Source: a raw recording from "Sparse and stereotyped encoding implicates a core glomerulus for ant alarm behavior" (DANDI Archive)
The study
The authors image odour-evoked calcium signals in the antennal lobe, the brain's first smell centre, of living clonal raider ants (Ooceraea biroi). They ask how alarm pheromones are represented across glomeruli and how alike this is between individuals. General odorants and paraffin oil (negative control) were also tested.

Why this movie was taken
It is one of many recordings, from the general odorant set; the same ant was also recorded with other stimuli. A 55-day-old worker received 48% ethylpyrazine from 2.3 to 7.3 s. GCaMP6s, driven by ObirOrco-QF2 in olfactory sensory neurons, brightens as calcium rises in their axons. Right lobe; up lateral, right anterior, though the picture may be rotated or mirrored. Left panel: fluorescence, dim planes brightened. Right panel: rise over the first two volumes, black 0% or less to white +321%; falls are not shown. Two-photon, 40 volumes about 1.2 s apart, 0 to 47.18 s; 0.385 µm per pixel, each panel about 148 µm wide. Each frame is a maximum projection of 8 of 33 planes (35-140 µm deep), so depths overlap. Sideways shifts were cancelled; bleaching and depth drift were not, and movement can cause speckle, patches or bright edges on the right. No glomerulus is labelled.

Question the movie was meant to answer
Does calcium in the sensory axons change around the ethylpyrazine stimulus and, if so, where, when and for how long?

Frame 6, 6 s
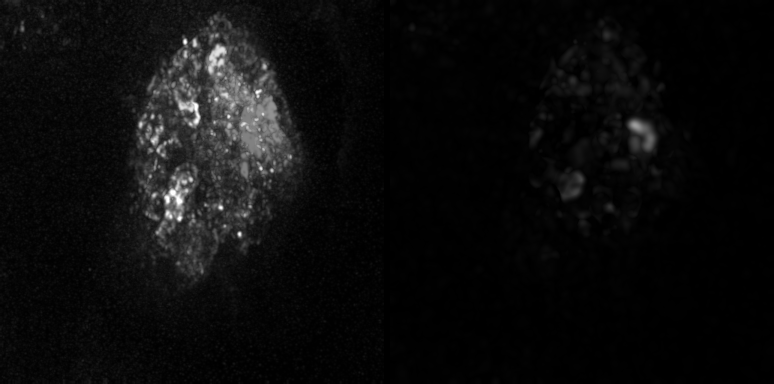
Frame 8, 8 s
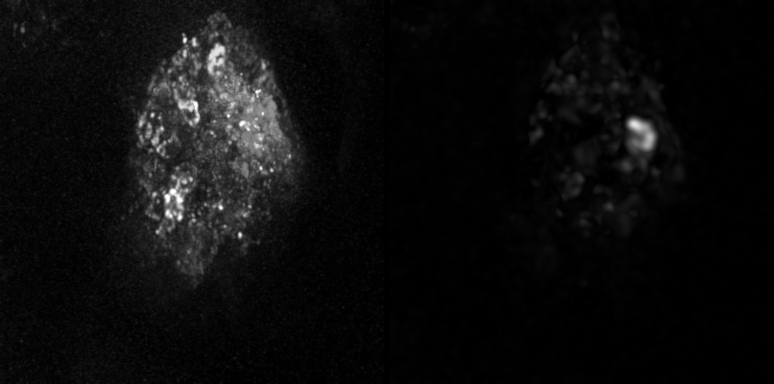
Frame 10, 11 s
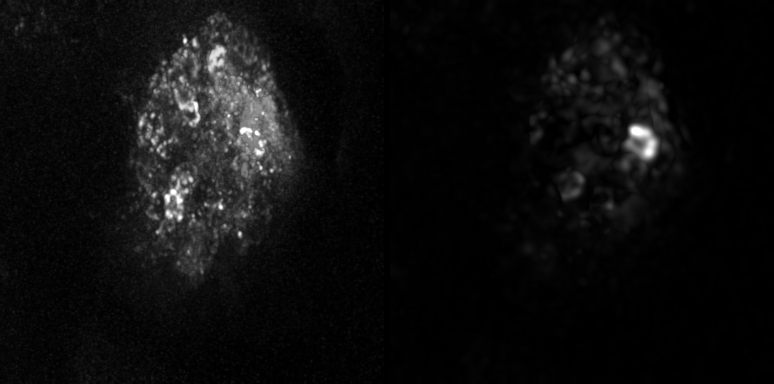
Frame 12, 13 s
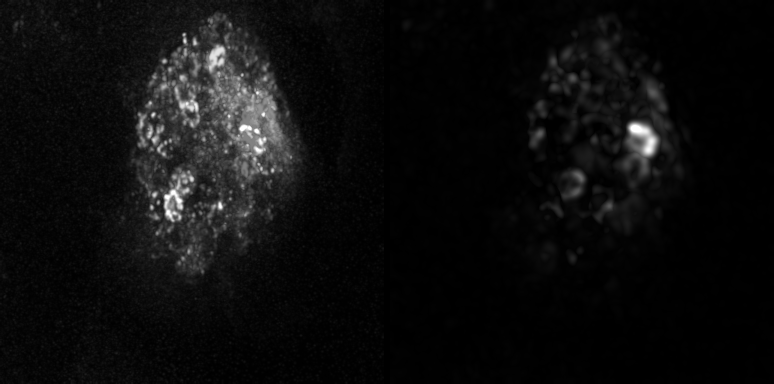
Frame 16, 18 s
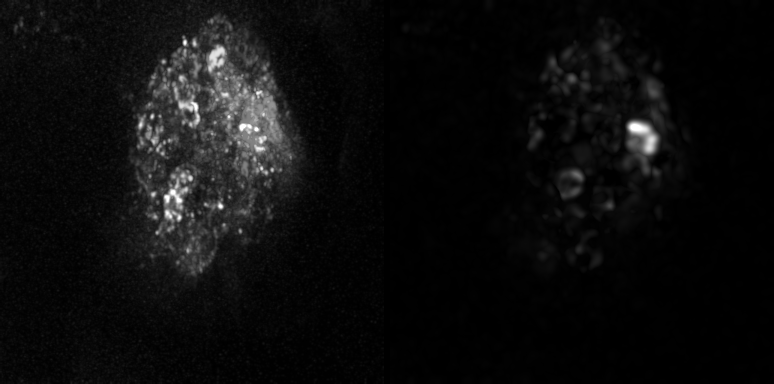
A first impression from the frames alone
Sensory-axon calcium stays near its plateau about 40 s after a 5 s odour. Seen: the rise starts at 5 s, plateaus by 12-13 s and is still strong at 47 s. It survives at 28 s, when the axon texture looks much as it did at 0 s. Known: GCaMP6s decay should take seconds or less, and the medial neighbour's signal fades in the same movie, so the indicator and preparation can report a fall. Inference: the odorant may linger at the receptor or in antennal lymph, the neurons may keep firing as an alarm-like after-state, or presynaptic calcium clearance may be slow in these axons. Persistence limited to one channel would let an ant hold a chemical signal after the plume has gone.

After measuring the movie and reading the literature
Ant smell signal outlasts a five-second odour
In four of four recordings (three ants) of a strong five-second puff of ethylpyrazine, the strongest-responding site in the brain's first smell centre was still at least two-thirds as bright some 35-40 s later, but this may simply mean that the odour lingered, and other sites often stayed bright too.

Tests that could decide the cause (odour concentration at the antenna, spikes, paraffin oil, single planes) were not available. What can be said is about the signal.

In 4 of 4 ethylpyrazine trials, from 3 ants, the strongest early site was still at 0.68 or more of its early level at 42-47 s; in 0 of 2 other-odour trials was that so (isopropanol 0.02, 4-methyl-3-hexanol 0.24). Sites were picked from 9.7-14.5 s only, blind to the tail. In the main movie the ring rises from 5% to about 280% by 11-13 s and is 256% at 47 s, falling with a fitted constant of about 220 s.

Could the projection make this? The dF/F panel takes the largest value over eight planes, the lobe drifts in depth, and the site partly clips in 14-24 of 40 frames. In this ant, drift cannot be the whole cause: late frames paired with plateau frames of matching texture keep 0.79-0.97 in the main movie and a median 0.71 in the second trial, and the left panel agrees. The exact flatness is less secure. In the two other ants the matching fails (r 0.13 and 0.46), one site climbs while clipped and drifting, and a neighbouring disc in the other ends at 0.22. Persistence there is seen but not depth-verified.

Two parts of the first reading do not hold. The medial ring is no control for decay: it follows drift (r = -0.90) and returns later. And persistence is not one channel's property: 6 of 7, 3 of 7, 3 of 7 and 4 of 4 secondary sites in the ethylpyrazine movies keep at least half their early value. In the main movie those are weak and drift-linked, but two other ants have strong ones. The proper evidence that the preparation can report a fall is isopropanol in this ant, at a different site about 13 µm away.

Cause is untested. A very strong dose lingering on surfaces or in sensillum lymph explains several sites persisting together, and I prefer it at about 65%. Slow receptor deactivation or continued firing remains possible, since sites in one movie differ; slow calcium clearance is less likely. The related methods describe constant air flow but, in the passages read, no odour trace. An alarm-like after-state has no support: ethylpyrazine excited none of six alarm-responsive glomeruli.

The nearest paper opened, PMC11265976, notes one slowed decay, to 3-hexanone, in this species; prolonged sensory-axon calcium is known in flies. The source paper could not be read. What is left is a repeatable long tail to one odour with an open delivery confound.

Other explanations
1. Slow receptor deactivation or continued firing in particular sensory classes, about 23%. For: sites in one movie differ in persistence (0.21 to 0.92 in rec_15991011, though motion and drift are strong there); odorant-specific slow deactivation is known from Drosophila OBP mutants (PMC9028461). Against: persistence is not limited to one site; no electrophysiology or odour trace.
2. Slow axonal calcium clearance or GCaMP saturation/buffering, about 7%. For: very large dF/F. Against: a strong 4-methyl-3-hexanol response (about 245%) decays with tau about 25 s in another ant and site. Not excluded, because isopropanol gave only about 35-40% at this ant's ethylpyrazine site.
3. Depth drift, projection or clipping as the main cause: under 3% in this ant's two trials (matched frames, left panel); these do affect plateau shape there, and they remain unresolved for the size of the tail in the two other ants.
4. Alarm-like after-state, under 2%. The same laboratory found no ethylpyrazine excitation in six alarm-responsive glomeruli of 15-20 d and 60-61 d ants; behaviour was not tested here.
5. Damage or a general calcium rise: unlikely, since the signal is local and repeats at the same site in two trials.

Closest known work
Nearest: PMC11265976 (opened): same species, indicator, odour and laboratory; reports a slower decline of the 3-hexanone response in PG_b of old ants. Differs: another odour, an alarm glomerulus, no ethylpyrazine tail in the passages read. What is left as new: a tail of about 40 s to ethylpyrazine at a strong non-identified site, cause unknown.
PMC5960692 (opened): Drosophila ORN axon calcium can be prolonged after odour offset, with a PID-checked pulse and suction. Differs: most positive responses reached baseline within the 20 s recording; lower doses; 10 s stimulus.
PMC2841603 (opened): Camponotus projection neurons return over several seconds, some with a prolonged tonic component. Differs: second-order cells, 1 s odour, seconds rather than 40 s.
PMC9028461 (opened): review; OBP and odorant-degrading-enzyme mutants prolong receptor-neuron responses, odorant-specifically in one case. Differs: Drosophila mutants.
PMC3499765 (opened): receptor type sets Drosophila sensory-neuron dynamics; pulses up to 2 s.
A recalled lead on 'supersustained' fly responses was searched for and not found, so it is not used.

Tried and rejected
Depth drift as the whole cause in this ant: rejected by matched-depth frames. The same matching in the other two ants: run, not valid (r 0.13 and 0.46). The medial ring as an in-movie control: rejected, it is drift. One-channel persistence: rejected by counting secondary sites. The isopropanol and ethylpyrazine sites as one glomerulus: rejected, about 13 µm apart after registration. Isopropanol at the ethylpyrazine site as a decay control: weak, about 35-40% at 8-14 s, still about 30% at 36-39 s, then 2-6% at the end, too small and too drift-prone to decide. Pre-stimulus brightness across trials as a test for a minutes-long tail: inconclusive, contrast set per movie and trial order unknown. rec_16004343's continuing climb as a true ramp: not trusted, clipped and drifting.

